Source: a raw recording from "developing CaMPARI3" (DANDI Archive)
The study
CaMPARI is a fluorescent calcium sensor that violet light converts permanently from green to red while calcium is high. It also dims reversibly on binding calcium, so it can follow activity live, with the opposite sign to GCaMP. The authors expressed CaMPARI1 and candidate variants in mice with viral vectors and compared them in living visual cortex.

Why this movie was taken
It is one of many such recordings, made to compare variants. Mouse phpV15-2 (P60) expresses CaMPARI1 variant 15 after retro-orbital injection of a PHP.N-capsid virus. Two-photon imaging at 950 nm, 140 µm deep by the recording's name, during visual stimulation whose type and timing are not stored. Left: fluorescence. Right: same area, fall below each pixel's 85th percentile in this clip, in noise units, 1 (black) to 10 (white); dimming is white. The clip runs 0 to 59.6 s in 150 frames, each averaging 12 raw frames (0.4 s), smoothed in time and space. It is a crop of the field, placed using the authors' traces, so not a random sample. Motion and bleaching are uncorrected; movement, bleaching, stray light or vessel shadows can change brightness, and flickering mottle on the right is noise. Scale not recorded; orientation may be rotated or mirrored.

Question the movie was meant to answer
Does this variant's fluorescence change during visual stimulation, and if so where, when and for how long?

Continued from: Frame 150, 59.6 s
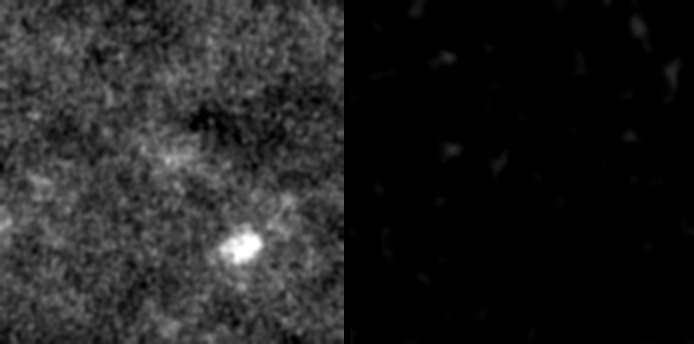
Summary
Neurons in visual cortex, probably upper layer 2/3, carry CaMPARI1 variant 15. When a neuron fires, calcium enters through voltage-gated channels, binds the sensor and dims it; pumps and exchangers then clear the calcium, and brightness returns. The bright neuron begins about 20% below its upper level, measured as brightness above the surrounding neuropil, and recovers by 2.4 s, perhaps the end of earlier firing. It then stays near that level until about 27 s, apart from small dips. From 27 to 35 s weak dimming comes and goes over its soma. From 35.2 s the dimming deepens, reaching about 37% at 37.6 s; it holds until 40.4 s and recovers gradually by about 43.6 s. Repeated spikes probably loaded the cell until firing slackened. No comparable transient follows. Meanwhile the neuropil across the whole field dims by 2 to 4% at roughly 8 s intervals, and the neuron's smaller dips mostly accompany these. The diffuse cell gives no convincing response of its own. Neurites sharpen and blur throughout, probably as tissue moves through focus.

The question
The movie answers this partly. The fluorescence did change, in two ways. First, one neuron's soma dimmed strongly from about 35 to 43 s, with a weaker lead-in from 27 s. The frames at 35.6, 36.4, 37.6 and 40.4 s show the dimming, and those from 41.2 to 43.6 s its gradual reversal. Dimming that filled a soma keeping its place, while the nearby neuropil hardly changed, favours calcium over bleaching or sideways movement, although focal shifts may have contributed.

Second, the neuropil dimmed together near 6.8, 14.2, 22.0, 31.6, 38.4, 48 and 54.4 s. A period of 8.0 s accounts for about 60% of its variation. Another recording from the same mouse has nearly the same period, and at nearly the same phase counted from the start of its recording, which suggests a stimulus cycle. Related CaMPARI experiments used 4 s gratings separated by 4 or 8 s of grey (PMC9871923), so an 8 s cycle is plausible here. Stimulus times are missing, so this remains an inference. The large somatic transient happened once and cannot be assigned to vision, and the crop was placed using the authors' traces.

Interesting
1. The somatic dimming built steeply over about 2.5 s, held for about 3 s, and took another 3 s or so to reverse. Sustained firing, or sensor saturation, could explain the hold. Slow unbinding could explain the gradual recovery: purified CaMPARI1 releases calcium with a time constant of about 3.4 s (PMC6202339). Confidence is moderate in the time course and low in the cause, and this variant's unbinding rate is not known here. Cell-attached recording during imaging would separate firing from sensor kinetics.

2. The neuron dimmed weakly from about 27 s, before the full transient, while the neuropil held steady. Small bouts of firing could have preceded the larger one, though focal shifts fit too. Confidence is moderate that the dimming belongs to the cell and low in its cause. Motion-corrected traces with a calcium-independent reference fluorophore would test it.

3. The neuropil dips recur about every 8 s. Gratings evoke reliable, widely coherent calcium signals in the neuropil of mouse visual cortex (PMC5519560), which this sensor would report as dimming. But gratings also lower the fluorescence of GFP, which does not sense calcium, through blood flow (PMC12119086). Confidence is fairly high in the rhythm, moderate in a stimulus origin and low in calcium as its cause. Aligning trials to recorded stimulus times, with a calcium-insensitive control, would decide. The field also brightens slowly through the clip, opposite to bleaching, for reasons this clip cannot show.

